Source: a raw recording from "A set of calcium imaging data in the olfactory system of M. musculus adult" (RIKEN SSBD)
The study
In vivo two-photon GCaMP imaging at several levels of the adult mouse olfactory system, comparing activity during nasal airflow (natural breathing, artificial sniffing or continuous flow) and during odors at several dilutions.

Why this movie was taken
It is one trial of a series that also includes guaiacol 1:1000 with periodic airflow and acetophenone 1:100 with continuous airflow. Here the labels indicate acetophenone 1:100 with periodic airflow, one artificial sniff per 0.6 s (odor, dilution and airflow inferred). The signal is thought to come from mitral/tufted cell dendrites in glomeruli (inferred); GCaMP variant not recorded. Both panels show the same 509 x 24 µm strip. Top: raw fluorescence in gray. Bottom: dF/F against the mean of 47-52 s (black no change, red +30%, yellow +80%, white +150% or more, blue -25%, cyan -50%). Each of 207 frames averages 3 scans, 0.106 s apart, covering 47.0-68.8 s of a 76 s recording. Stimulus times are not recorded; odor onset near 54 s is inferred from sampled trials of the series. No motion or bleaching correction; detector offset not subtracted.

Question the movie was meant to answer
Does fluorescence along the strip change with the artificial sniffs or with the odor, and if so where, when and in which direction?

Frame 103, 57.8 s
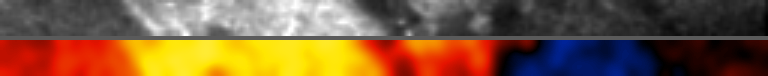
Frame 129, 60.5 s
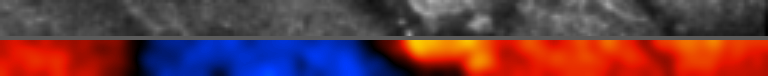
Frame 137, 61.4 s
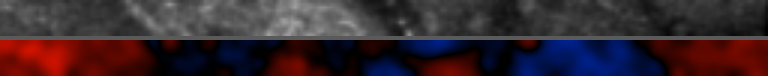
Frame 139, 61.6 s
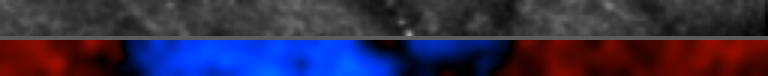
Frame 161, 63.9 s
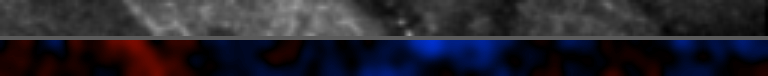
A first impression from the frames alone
Abrupt silence and deep calcium undershoot after the last odor burst, with rhythm rebuilt over about three sniffs. Seen: after undiminished bursts up to 60.1 s, the zone is already clearly below its mean at 60.5 s, makes no burst near 60.7 s, sinks to about 40% below the mean at 61.1 s (notes), only reaches its mean at 61.4 s and then rebuilds. Other territories are still raised at 60.5-60.7 s. From the notes: other trials show the drop too, including continuous airflow, so a skipped sniff is not needed. Inference: the end of odor triggers post-excitatory inhibition, or uncovers receptor neurons that have adapted and no longer answer plain airflow. A glomerulus that showed no visible fatigue during odor but fails at offset is notable, because adaptation could have been hidden by a strong stimulus.

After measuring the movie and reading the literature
Smell's end silences one glomerulus for one sniff
In all six trials examined, when an odor of about six seconds ends, the same strongly driven glomerulus in one mouse olfactory bulb dims well below its pre-odor level, and in the four trials with artificial sniffs it shows no burst at the next sniff while a neighbouring area keeps its rhythm; the cause was not tested.

What could not be tested comes first: no blank, valve trace, receptor-terminal image, drug or calcium-insensitive channel exists here. The cause is therefore open.

What is seen is firm. Before odor, one broad territory, probably one glomerulus, brightens with every artificial sniff. During odor each sniff gives a much larger burst. After the last one, at 60.12 s, its signal falls without interruption to -60% at 61.07 s, below its usual troughs near -40%. The drop occurs in 6 of 6 trials, with two odors and both airflow modes, and comes one sniff later in trial 147, whose odor is also later. In 4 of 4 periodic trials the next burst is missing: no frame in that cycle rises, whereas each of the 45 pre-odor cycles tested does.

The right-hand territory stays on schedule, with amplitude at or above pre-odor. The sniff rhythm therefore continued. Because that territory peaks in opposite phase, this does not prove an unchanged flow waveform.

Lateral motion is at most 0.2 pixel in all six trials. Fine structure within the dimmed zone does change, which might suggest a plane shift, but right-hand territories keep theirs in the same frames and the zone's pattern returns. Selective dimming of active dendrites fits better. Averaging three scans cannot hide a burst of this width.

Two parts of the first reading need narrowing. Bursts do not fatigue in the two periodic acetophenone trials, but decline by 14-16% with guaiacol and 22-29% in continuous flow. Rebuilding over about three sniffs fits acetophenone only: amplitude is normal by cycles 2-3. After guaiacol it is a little over half of normal then, about 80% in cycles 4-5, and the mean remains 11-12% low at the end.

The likeliest cause (inference, about 50%) is adapted receptor input, so that neither ongoing nor airflow drive suffices once odor stops. Bulbar inhibition after strong firing (about 35%) is close behind. In its favour, acetophenone burst size recovers before the mean, and guaiacol drop depth follows odor drive. Against simple adaptation, the strongly driven right territory loses no rhythm, and the left loses rhythm without dipping after guaiacol.

Input-linked suppression in mitral/tufted dendrites (PMC8059884) and peripheral habituation (PMC4585128) are known. What remains is a fast, offset-locked case in one territory. The probable source paper was not opened; its Figure 8/S8 may plot this series. An odor-free blank with the same valve switch, and paired imaging of terminals and dendrites, would decide.

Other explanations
1. Inhibition or afterhyperpolarisation inside the bulb after strong firing (about 35%). Seen in its favour: the drop follows strong bursting; the floor is below ordinary troughs; burst size recovers before the mean with acetophenone; across columns larger odor peaks go with deeper drops in guaiacol trials (r -0.78, -0.80). Against: equally large bursts during odor are each followed by another burst; the column relation is weak with acetophenone (-0.07 to -0.32). Not separable from adaptation here.

2. Lateral inhibition from still-active neighbours (about 7%). For: other territories are raised at 60.5 s with acetophenone. Against: after guaiacol they are near baseline, yet the drop is as deep and recovery slower.

3. Valve or flow change at odor offset as sole cause (about 5%). For: no blank; in continuous trials the 0.6 s rhythm exists only during odor, so offset also ends a pulsing condition; the right territory is in opposite phase, so it shows that the sniff rhythm continued, not that the flow waveform was unchanged. Against: its timing and amplitude are kept in 4/4.

4. Axial motion or data handling (about 3%). The zone's fine structure does change (r 0.61-0.81), which on its own could suggest a plane shift; but right-hand territories hold 0.93-0.96 in the same frames, the left 0.84-0.92, and the structure returns (late r 0.96-0.98). Local dimming of the active dendrites fits better. Averaging 3 scans cannot hide a burst three frames wide; no repeated frames and no zero pixels in the zone during the drop. About 1% of zone pixels saturate during odor, which could slightly clip bursts and understate fatigue.

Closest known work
Nearest opened: PMC8059884 (passages read). Same: mitral/tufted dendrites, repeated inhalations, calcium suppression nearly always accompanied by reduced glutamate input, receptor-neuron adaptation offered as one cause. Differs: passages read describe no offset dip with loss of the next odor-free burst. What is left as new here: a sniff-resolved, offset-locked loss of the next burst in one territory while another keeps its rhythm, with a slower return after guaiacol than after acetophenone.

PMC4585128 (passages read): 30 s odor reduces later glomerular odor responses for minutes, attributed to the periphery. Differs: slower, tests odor rather than plain airflow.

PMC6597857 (passages read): artificial inhalation at 0.25 Hz; clean air excites 9.5% of superficial tufted cells and can suppress cells; residual odor may act after stimulation. Differs: no offset dip in passages read.

PMC3578271 (passages read): calcium rises at odor offset in juxtaglomerular cells. Opposite sign, other cells.

PMC3610170 (passages read): offset responses can reflect sniff bursts in awake mice. Differs: uncontrolled breathing.

PMC4672005 and PMC8275716: passages read give no offset dip. The former cites Patterson et al. 2013 on odor afterimages, not opened, which may be closer. The search covered open papers only.

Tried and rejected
- Skipped sniff as sole cause: disfavoured by the right territory.
- In-plane motion: not found in 6/6. Axial motion: cannot be excluded, but the structure change is local.
- Recording-clock artefact: disfavoured, trial 147 shifts by one sniff.
- Repeated frames and black clipping: none found.
- 'No visible fatigue during odor' as a general statement: holds in 2 of 6 trials only.
- 'Rhythm rebuilt in about three sniffs' as a general statement: fits acetophenone amplitude (2/2), not guaiacol (0/2).
- My first wording that bursts barely fatigue, and that post-odor silence is complete: both withdrawn.
- Drop depth against odor drive: inconclusive.
- Exponential recovery fit in trial 152: unusable (tau 22.9 s).
- Far territory's largest rise in the first post-odor cycle: not used, because it includes its delayed last odor burst.
- Speck brightness rises during the drop in acetophenone trials, so specks are not a calcium-free reference.

